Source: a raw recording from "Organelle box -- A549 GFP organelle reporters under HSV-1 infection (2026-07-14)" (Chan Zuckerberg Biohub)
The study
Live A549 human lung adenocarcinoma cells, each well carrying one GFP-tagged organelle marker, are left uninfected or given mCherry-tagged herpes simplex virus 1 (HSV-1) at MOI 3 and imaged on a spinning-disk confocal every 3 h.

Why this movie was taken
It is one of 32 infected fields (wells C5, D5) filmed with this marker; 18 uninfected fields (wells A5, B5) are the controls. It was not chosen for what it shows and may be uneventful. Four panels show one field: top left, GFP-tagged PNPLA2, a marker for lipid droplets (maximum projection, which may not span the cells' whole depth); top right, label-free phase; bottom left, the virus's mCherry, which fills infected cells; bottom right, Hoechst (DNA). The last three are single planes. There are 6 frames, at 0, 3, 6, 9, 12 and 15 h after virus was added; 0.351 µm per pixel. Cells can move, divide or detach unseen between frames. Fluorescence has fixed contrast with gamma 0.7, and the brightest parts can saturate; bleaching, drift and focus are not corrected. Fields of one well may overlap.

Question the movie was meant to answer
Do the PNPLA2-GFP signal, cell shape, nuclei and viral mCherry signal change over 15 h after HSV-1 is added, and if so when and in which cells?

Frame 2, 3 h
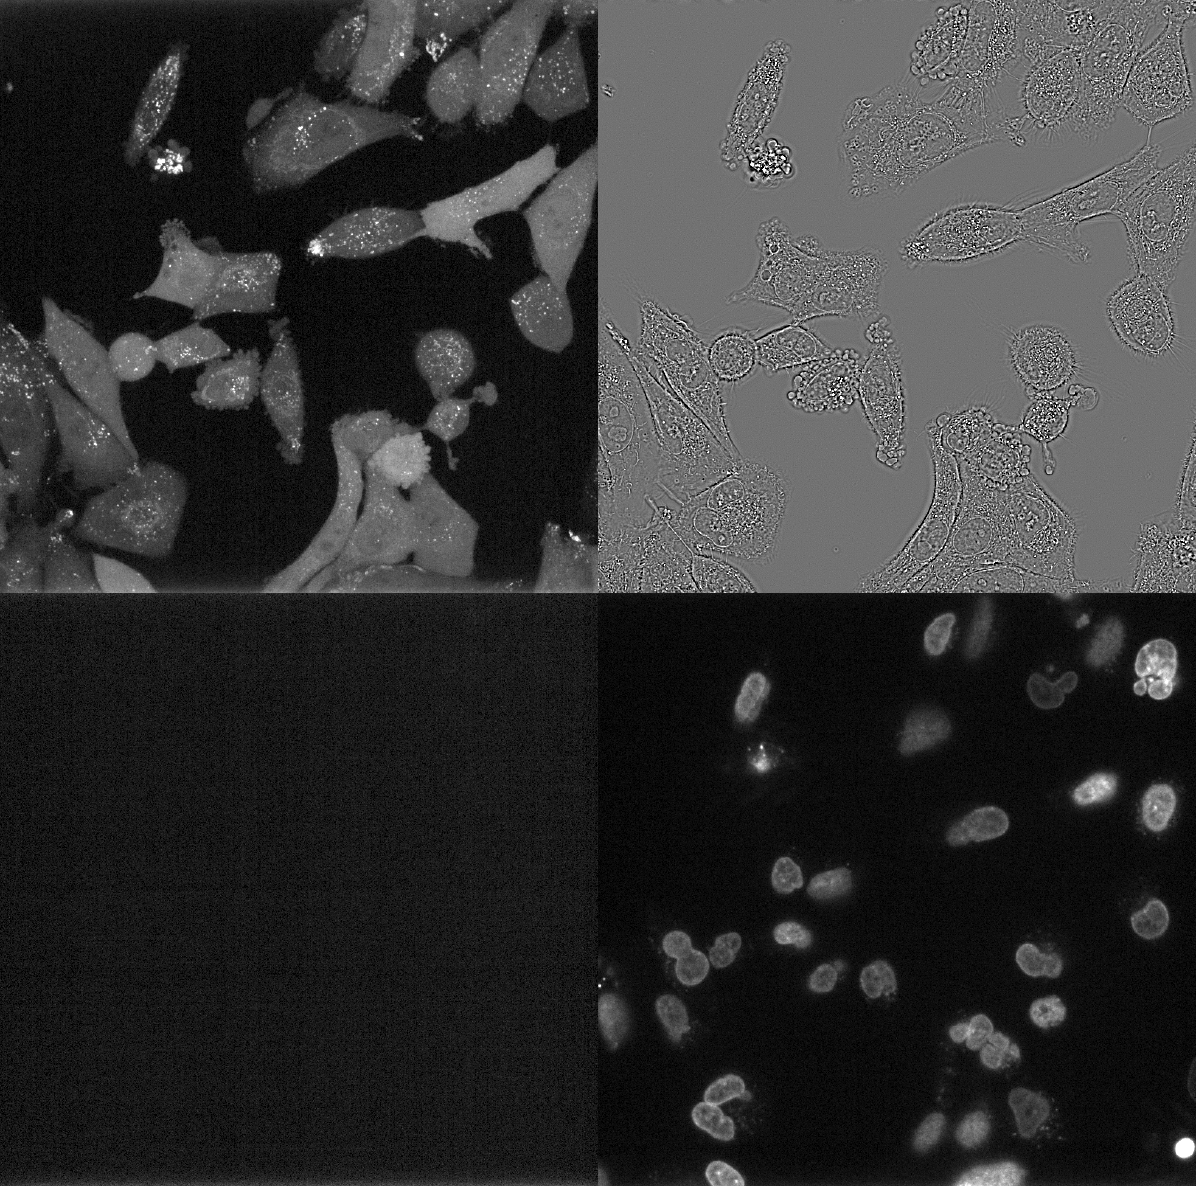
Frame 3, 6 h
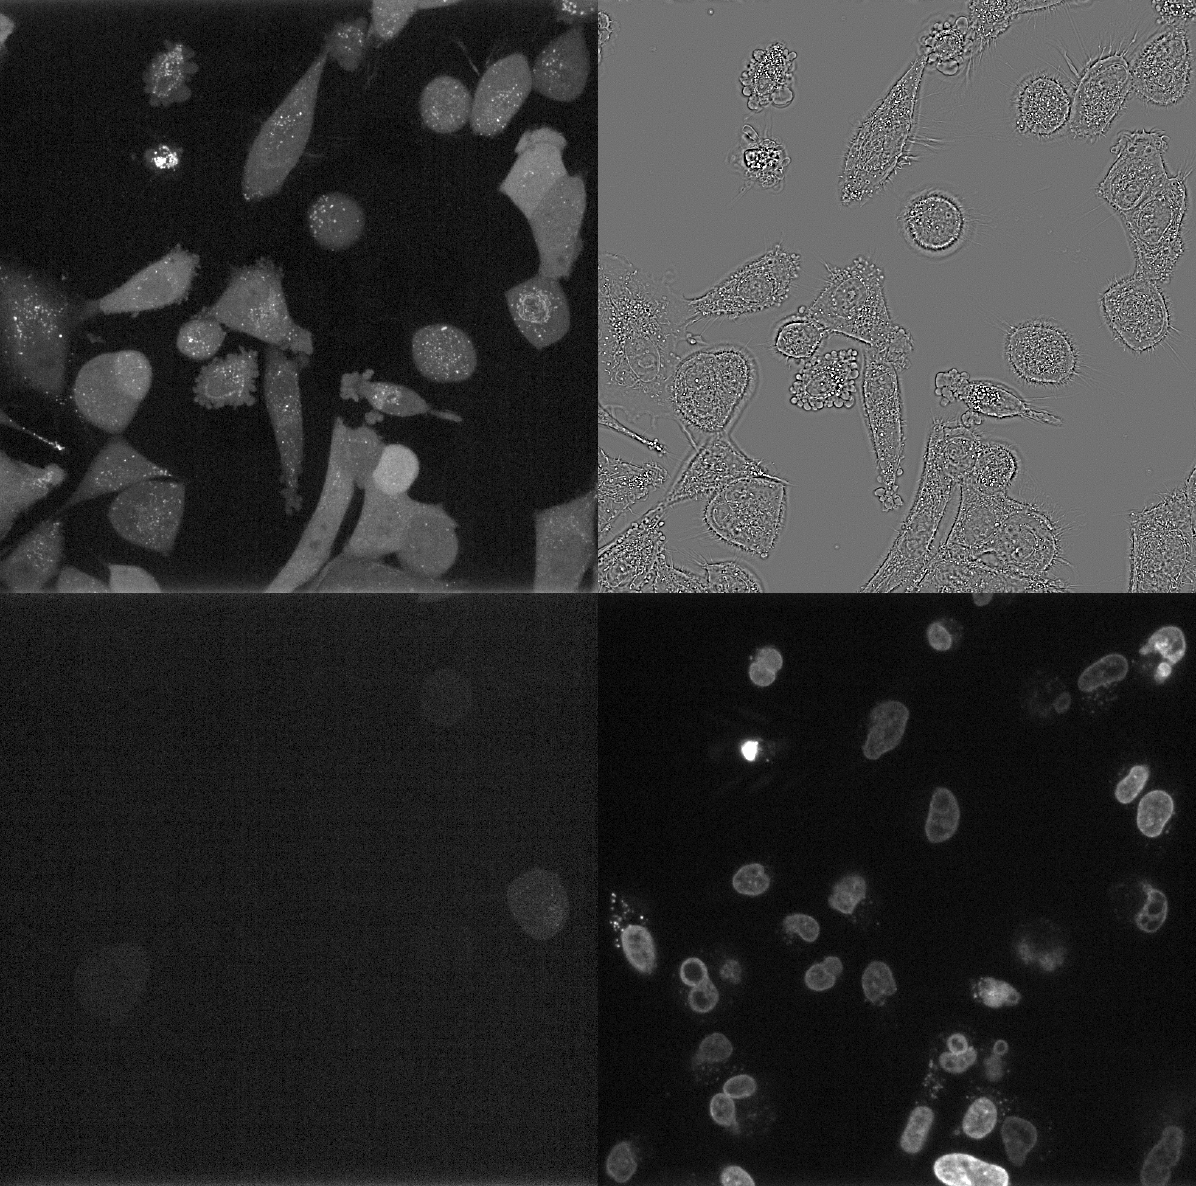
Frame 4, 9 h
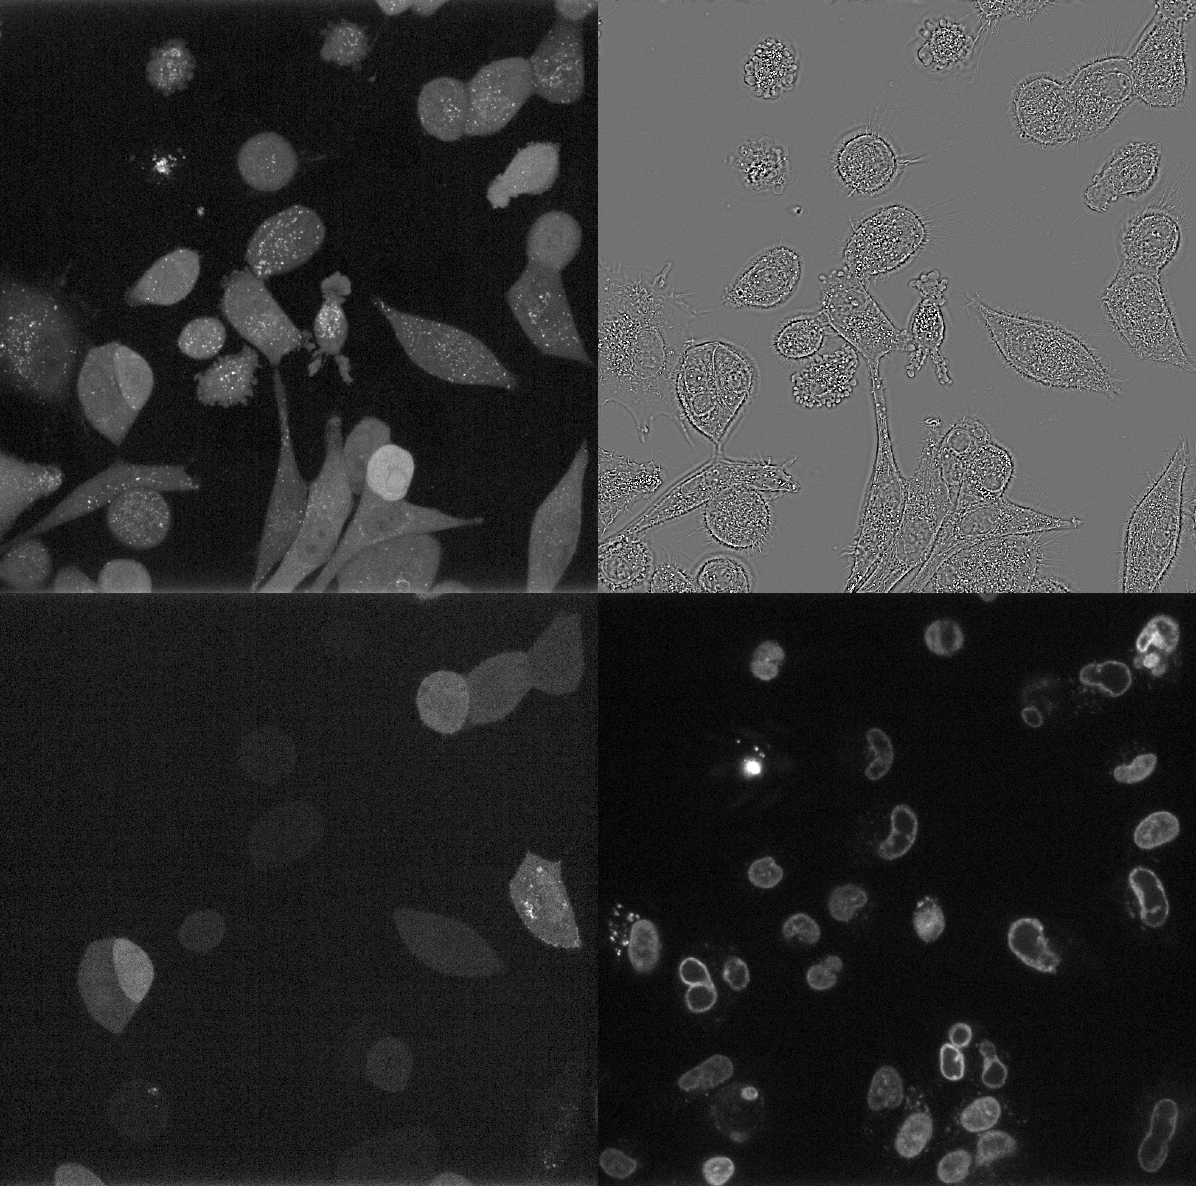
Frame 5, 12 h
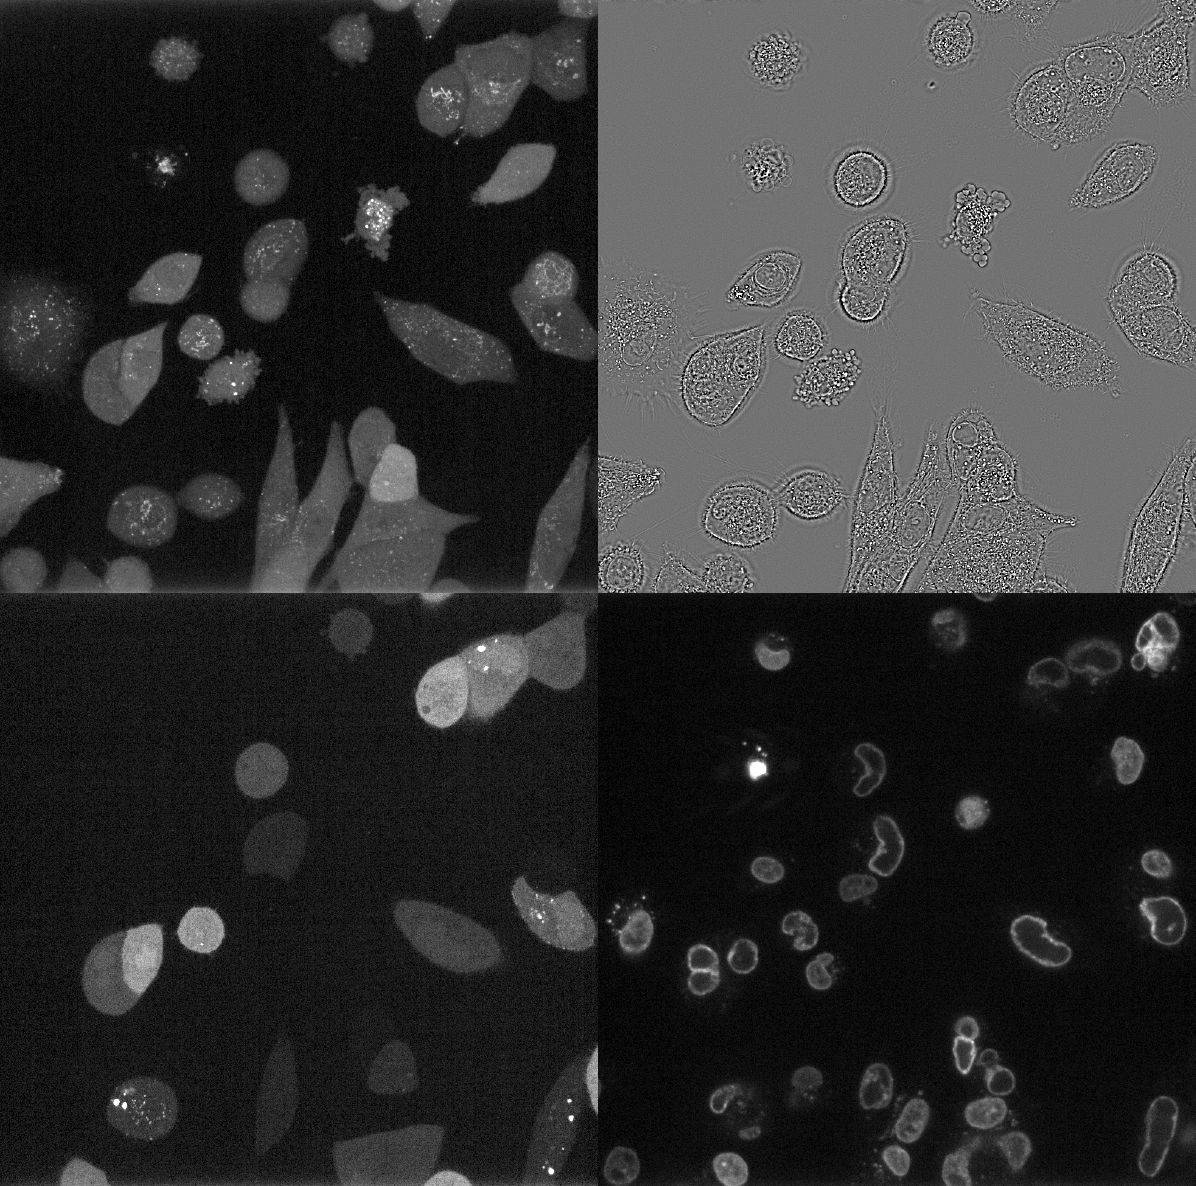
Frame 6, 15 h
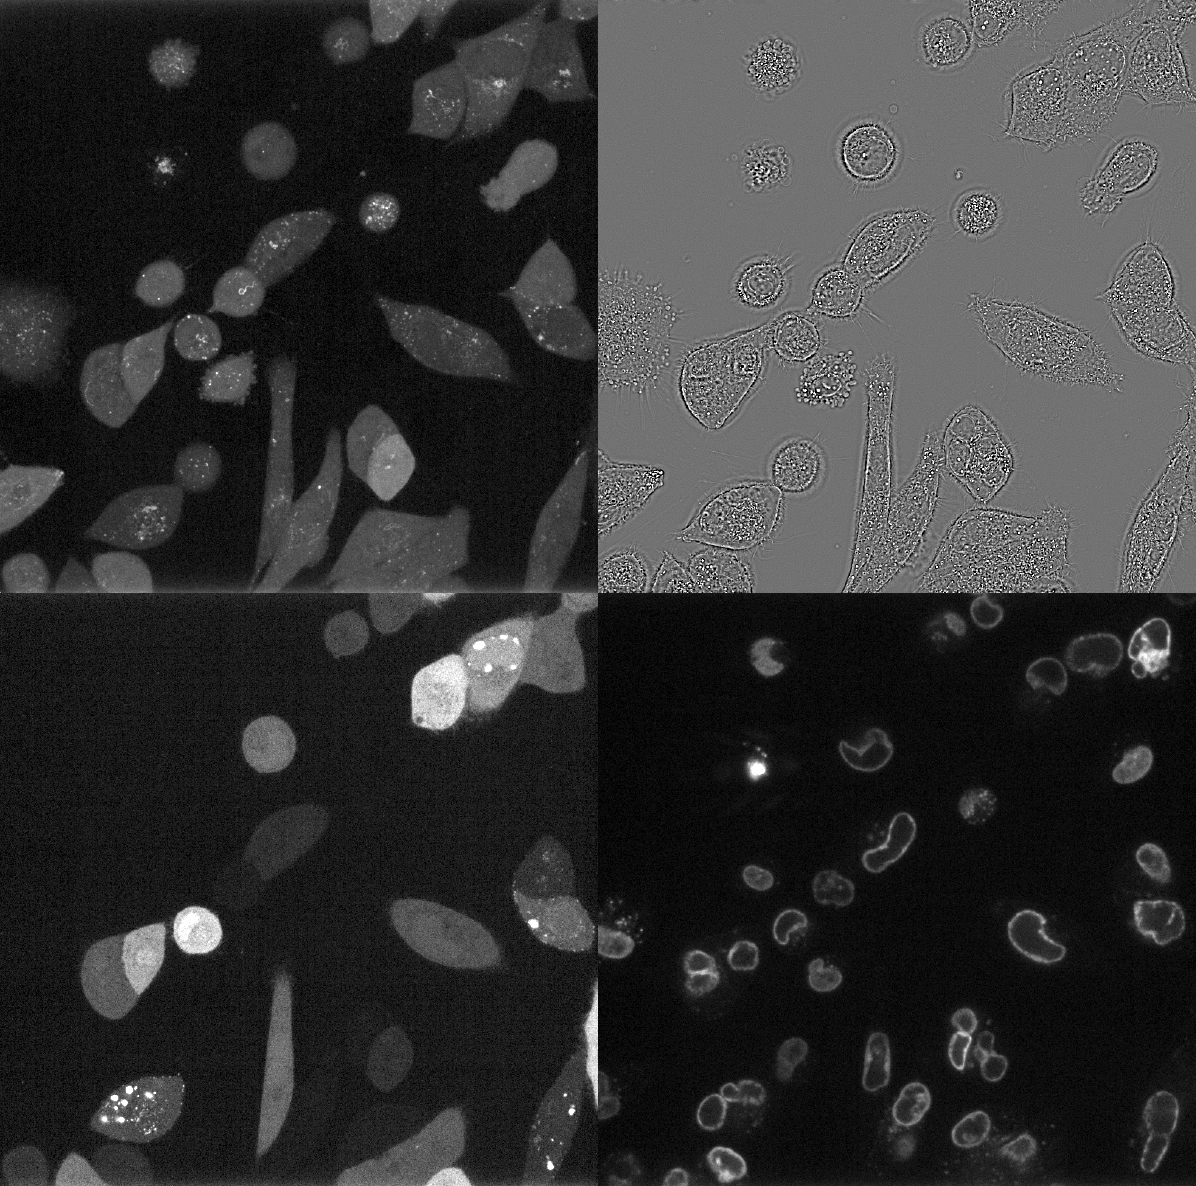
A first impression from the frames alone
Cells contract before any reporter appears, and some infected cells later re-spread. Seen: many cells lose spread area at 3 h with no detectable mCherry, and cover falls further by 6 h. The former diamond-shaped cell then re-spreads by 9 h as it turns positive, and other positive cells re-spread by 15 h. From the earlier notes: uninfected fields spread over the same hours, and contraction varies between infected fields. Known: alphaherpesvirus cytopathic rounding usually progresses rather than reverses. Inference: an early, transient contractile response (entry, tegument or innate signalling, or inoculum stress) may be separate from late rounding and may relax once viral gene expression is established.

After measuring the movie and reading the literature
Some herpes-infected cells round up, then flatten again
In four fields of lung cells given herpes virus the cell sheet shrank, in one well before the virus's red marker was visible, while two fields without virus spread; three infected cells checked by hand then stretched out again while the marker was present, but the cause was not tested.

What would decide the cause is missing. There is no mock inoculum, inactivated virus, inhibitor or imaging faster than 3 h, and handling of the control wells is not recorded. The behaviour is seen; its mechanism is untested.

Cell sheets contract in 4 of 4 infected fields by 6 h and in 0 of 2 uninfected fields, which spread. Label-free texture moves the same way, so loss of GFP or its maximum projection is not the reason. Timing differs by well. The two D5 fields have lost 14% and 26% of their cover at 3 h, with no visible mCherry. The two C5 fields are at -1% and 5%, and their phase cover is unchanged at 3 h; they contract by 6 h. Contraction before the reporter is therefore shown clearly in 2 of 4 fields, both from one well.

Three infected cells checked by hand rounded and later elongated, one in each of three fields. Only the diamond cell was cleanly measured from 0 h: 849 µm2, about 380 µm2 as a disc at 3 and 6 h, then 650-757 µm2 as a spindle. Its bent nucleus, position and returning tips make a swap unlikely, and its chromatin is not mitotic. Its mCherry climbs from background to +49 as it spreads and stays spread. A D5_12 cell goes from 380 to 633 µm2, and a C5_7 cell from about 190 to 346 µm2, both positive. The first reader's upper-right cluster re-spreads modestly by eye; the droplet-rich cell and branched group are weak cases.

Several measurements speak against a general recovery. Cover does not recover by 15 h in any infected field. Another D5_12 cell re-extends and then shrinks to 439 µm2. Many positive cells stay round. A tracker flagged 7 distinct cells, of which 3 were verified and some are probably merges. The C5_7 cell was already positive while round, so the order of expression and spreading is not fixed.

Virus is the likelier cause of contraction, but handling or dose could explain the difference between wells, and ordinary motility could explain the few re-spreading cells. Controls held no comparable round cells, so they cannot test re-spreading.

The nearest paper opened is PMC5425256: vaccinia contracts cells by ROCK, maximal near 3 h 40 min, then they respread. What is left here is a small description of a similar sequence with HSV-1 in A549 cells.

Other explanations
1. Ordinary onset of HSV cytopathic effect seen before a lagging reporter (about 50%; overlaps with the best explanation). For: mCherry is faint by 6 h and lags expression. Against: nothing decisive; clear rounding at 3 h in D5 is early but possible.
2. Inoculum, temperature or medium stress as main cause (about 25%). For: D5 loses 14% and 26% at 3 h, C5 -1% and 5%; some cells already bleb at 0 h. Against: C5 contracts later, and loss continues.
3. Re-spreading as ordinary shape change of motile living cells (about 35%). For: 3 hand-checked cells, picked by eye, and no recovery of field cover. Against: no compact round cells in 12 control frames, which also means controls cannot test it.
4. Mitosis: under 5% for the diamond cell (round at 3 and 6 h without condensed chromosomes); less firmly excluded for the other two.
5. Identity swap between frames: under 5% for the diamond cell, about 10% for D5_12 b and the C5_7 cell, substantial for the droplet-rich cell, branched group and other automatic tracks.
6. Projection, focus, bleaching or threshold artefact: under 5% for the direction of contraction and the diamond cell. GFP is a maximum projection, so thin lamellae may drop below threshold and a tall round cell shows its widest outline rather than its attached footprint; 0 h blur slightly inflates 0 h cover. The single-plane phase shows the same shape changes.

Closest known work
NEAREST: PMC5425256 (opened at passages): vaccinia contracts HeLa cells in the first hours, maximal at about 3 h 40 min, after which infected cells respread; driven by viral F11 through RhoC-ROCK. Same: early contraction then re-spreading, by cell area, in live cells. Differs: a poxvirus, known mechanism, fast imaging, mutant controls. Left as new: only the description of a similar shape sequence in 3 HSV-1-infected A549 cells, and early sheet contraction in 2 wells.
PMC6249643 (opened at passages): vaccinia shrinkage and recovery cycles, and cited early rounding with late flattening for vaccinia; HSV-1 in HeLa was analysed for late refractive-index change; passages read do not report transient HSV-1 contraction.
PMC5850386 (opened at passages): review; HSV-1 entry with Cdc42/RhoA, myosin IIA and MLCK, and alphaherpesvirus US3 acting on stress fibres and projections. Possible mechanisms; no contraction and re-spreading cycle in passages read.
PMC5676043 (opened at passages): tracked HSV-1-infected cells with shape and motility to predict infection; no such cycle in passages read.
PMC11496782 (opened): no relevant HSV or rounding passage returned.
PMC5086611, PMC13431605 (not opened): US3 and actin remodelling in EHV-1 and HSV-1.

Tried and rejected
Automatic tracking of compact round cells: 22 tracks started at 3 or 6 h (the same cell can start twice), 10 flagged as re-spreading, which are 7 distinct cells (2 main, 4 D5_12, 1 C5_7). It finds the diamond cell (positive control), but only 3 of the 7 were checked by hand, and some may be merges with neighbours (D5_12 512 to 914 µm2; main right-edge pair 431 to 746 µm2). No frequency is therefore claimed. It followed no round cell in C5_6 or the controls. Watershed areas for the upper-right trio and droplet-rich cell were partly wrong; diamond area at threshold 50 is clipped at 15 h. Fixed and Otsu cover depend on dimming, so background-relative cover and phase were preferred.

